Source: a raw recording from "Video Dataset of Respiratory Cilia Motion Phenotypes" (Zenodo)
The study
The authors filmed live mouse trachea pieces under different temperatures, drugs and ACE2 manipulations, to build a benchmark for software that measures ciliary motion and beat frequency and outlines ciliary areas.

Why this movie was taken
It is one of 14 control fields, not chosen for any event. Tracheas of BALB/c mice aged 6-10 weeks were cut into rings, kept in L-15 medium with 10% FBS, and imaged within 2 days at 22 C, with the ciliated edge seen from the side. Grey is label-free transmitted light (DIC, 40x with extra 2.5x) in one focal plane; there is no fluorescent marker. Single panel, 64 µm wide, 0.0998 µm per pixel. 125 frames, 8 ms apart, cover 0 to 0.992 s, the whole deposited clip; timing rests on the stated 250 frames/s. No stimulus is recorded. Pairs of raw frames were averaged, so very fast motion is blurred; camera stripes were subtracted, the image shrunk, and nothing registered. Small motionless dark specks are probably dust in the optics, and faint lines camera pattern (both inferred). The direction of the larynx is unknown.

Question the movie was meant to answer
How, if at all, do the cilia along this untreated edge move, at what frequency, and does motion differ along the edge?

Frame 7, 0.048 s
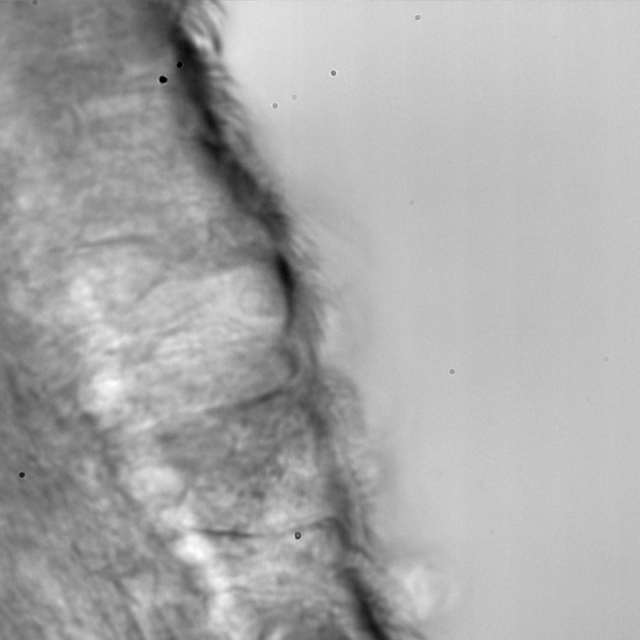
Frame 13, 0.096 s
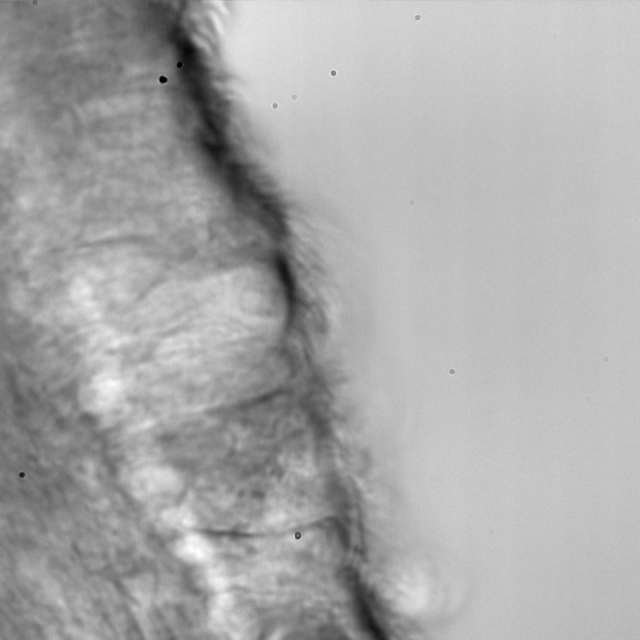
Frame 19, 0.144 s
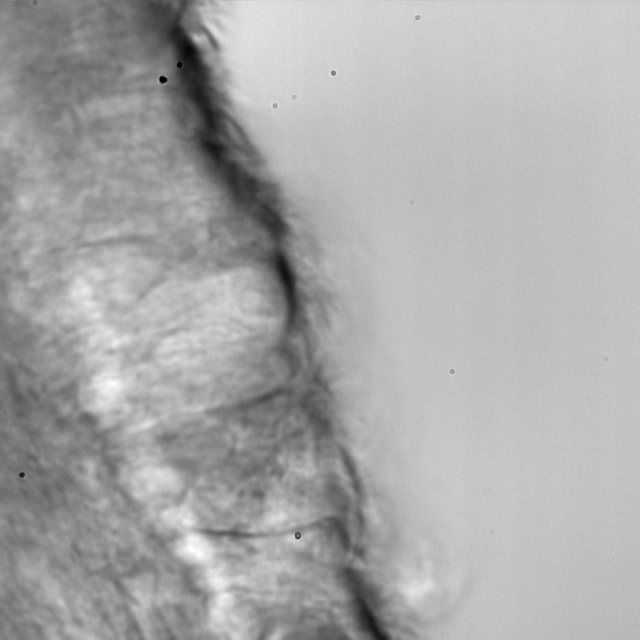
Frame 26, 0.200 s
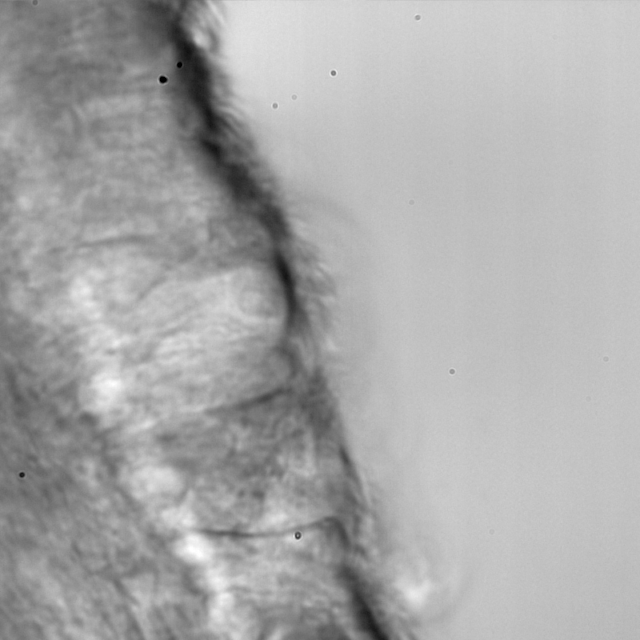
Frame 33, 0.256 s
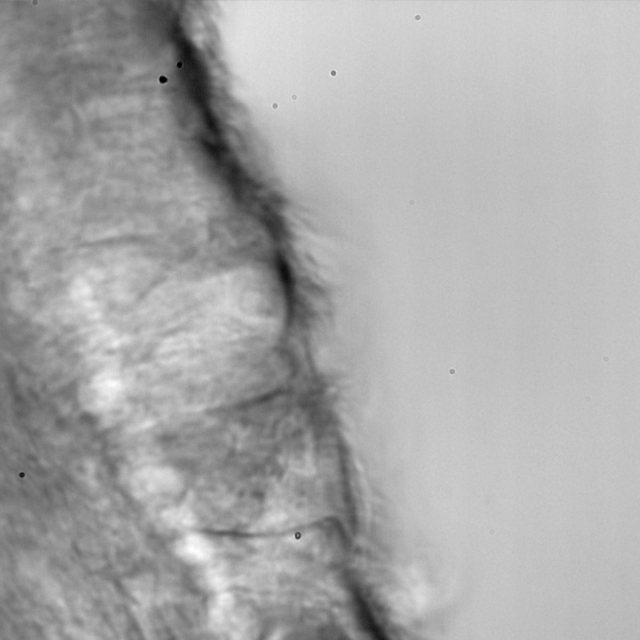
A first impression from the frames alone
Within one cell the cilia go down far end first but rise near end first, a last-down, first-up order. Far cilia lie down by about 0.05 s and near ones by 0.14 s. Near ones lift from about 0.30-0.34 s and far ones from about 0.37 s. The fold repeats near 0.52-0.61 s and the rise near 0.75-0.85 s. A single waveform travelling across the cell would send both events the same way with the same lag. Here the far cilia spend longer low and the near ones longer raised, so the fraction of the cycle spent low varies across one cell. One idea is steric stacking: near cilia tip over the far ones, so the far must fold first and the near, lying on top, must lift first, like roof shingles. The reversed order is visible in two cycles; the stacking mechanism is a guess.

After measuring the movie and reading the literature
Flattened cilia appear far-first but clear near-first
On one slowly beating stretch of mouse windpipe surface, in 2 of 2 recorded beats the flattened layer of cilia appears first at one end but begins to clear from the other, although the differences are tens of milliseconds and overlapping cilia prevent assigning the order to individual cilia or a single cell.

What cannot be tested comes first. A sparse cell, labelled axonemes and a repeat in another movie were all lacking: 0 of 3 other movies were usable. Stacking as a cause is therefore untested, and the case rests on one stretch and two beats.

On this stretch of mouse tracheal surface the cilia beat about twice per second. The tissue is still and no frames are spliced. Tips sweep quickly towards the bottom of the frame, end flat, and return more slowly. I infer that the downward sweep is the effective stroke.

The first reader's order is partly there, in 2 of 2 beats. Flat strands appear at the far end at about 0.09 and 0.54 s, and near the border at about 0.11-0.14 and 0.59 s. The band then clears from its near end, retreating about 4-5 um in 0.1 s. Motion in the layer agrees over the whole window: downstrokes tend to start earlier far and end earlier near, though one height band fails in the second beat and several intervals touch zero.

Could projection produce this? Of 200 simulated carpets carrying one waveform and one lag, none gave both signs and one reached the measured difference. Imposed lags were recovered. So a real timing difference along the stretch is favoured, with the caution that the simulation is crude.

Much counts against the wider claim. The pattern does not survive as a smooth gradient: the two halves of the window disagree and change sign with height. Neighbouring windows show differences as large, of mixed sign. The earliest-folding places clear early, and time spent low is not clearly longer at the far end. A dark base zone, present with cilia upright, adds to apparent far persistence. Strands above the far half already rise at about 0.19 s, although their bases cannot be assigned.

The anatomy may explain this. Two dark base zones flank a pale gap, and the farthest strands may belong to the next cell. Near strands visibly lie over far ones. My reading (inferred) is two overlapping tufts with slightly different timing: far cilia go down a little earlier, near cilia land on top, and the pile is drawn back from the near side.

The record does not report it; the dissertation was unavailable. The nearest opened paper, PMC9680496, describes phase shifts between adjacent cilia. I found no opposite order of flattening and clearing in print. It is a modest, unreplicated observation.

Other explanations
(1) Stroke duration is graded across one cell: about 15%. For: opposite slope signs over the whole window in 2 of 2 beats in the main height band; 0 of 200 single-wave nulls match; a simulated duration gradient gives a similar difference (0.01, 0.65). Against: signs differ or flip within the halves, V-shaped start times, lags of about 10-60 ms against a 16 ms smoothing sigma, mixed signs of equal size in neighbouring windows, no longer low time at the far end.

(2) Pure projection or measurement effect of one uniform wave: about 10%. For: strongly bent synchronous carpets gave up to +0.34 ms/px; single-wave differences reached 0.54. Against: 1 of 200 and 0 of 200.

(3) Steric stacking as the cause: about 10%. For: overlap seen. Against: no force or perturbation test, no sparse-cell comparison, strands above the far half move up early.

(4) The farthest strands (y 520-555) are the next cell's cilia. Possible and not excluded, since the border curves along the surface to about y 545-550; it would remove much of the far-first fold. It can combine with the best explanation.

(5) Drift or splicing: under 2%. Pair-averaging of raw frames and 8 ms sampling blur times by less than the 45-110 ms band lags, but are not negligible against the smaller velocity lags.

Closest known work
Nearest: PMC9680496 (opened, passages read), review of multiciliated-cell coordination. Same: fast effective and slow recovery stroke, small phase shifts between adjacent cilia, antiplectic waves. Left as new: opposite order of flat-layer appearance and clearing along one stretch.

PMC11048255 (opened, passages read), review of metachronal motion. Same: curved recovery close to the surface; crowding differs between strokes with wave direction. Differs: no opposite order in the passages read.

PMC6678682 (opened, passages read), mucociliary modelling review. Same: cilia bend to the surface in recovery. It cites Sanderson and Sleigh 1981 on rabbit trachea, not opened, which could contain related detail.

PMC10556628 (opened, passages read), model of nonreciprocal hydrodynamic coupling; it cites steric effects (Chelakkot et al. 2021, not opened). Differs: theory, no reversed order.

PMC9940908 (abstract only, not opened), zebrafish nose, local synchronization and metachronal waves; different organ and scale.

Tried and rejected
Strand-angle map: too noisy near the surface. Texture map and envelope height: low patch at y about 460-480 seen twice, no clean low envelope at the far end. Simulated lying-band timing: unreliable thresholds in gap runs, so only velocity slopes were compared. Sliding windows over four movies: mixed signs. Positive control: imposed lags of +/-0.5 and +/-1.0 ms/px recovered with the right sign and roughly the right size. Added at review: 200-run single-wave null and half-window split. The null favours a real timing difference; the split counts against a smooth gradient.

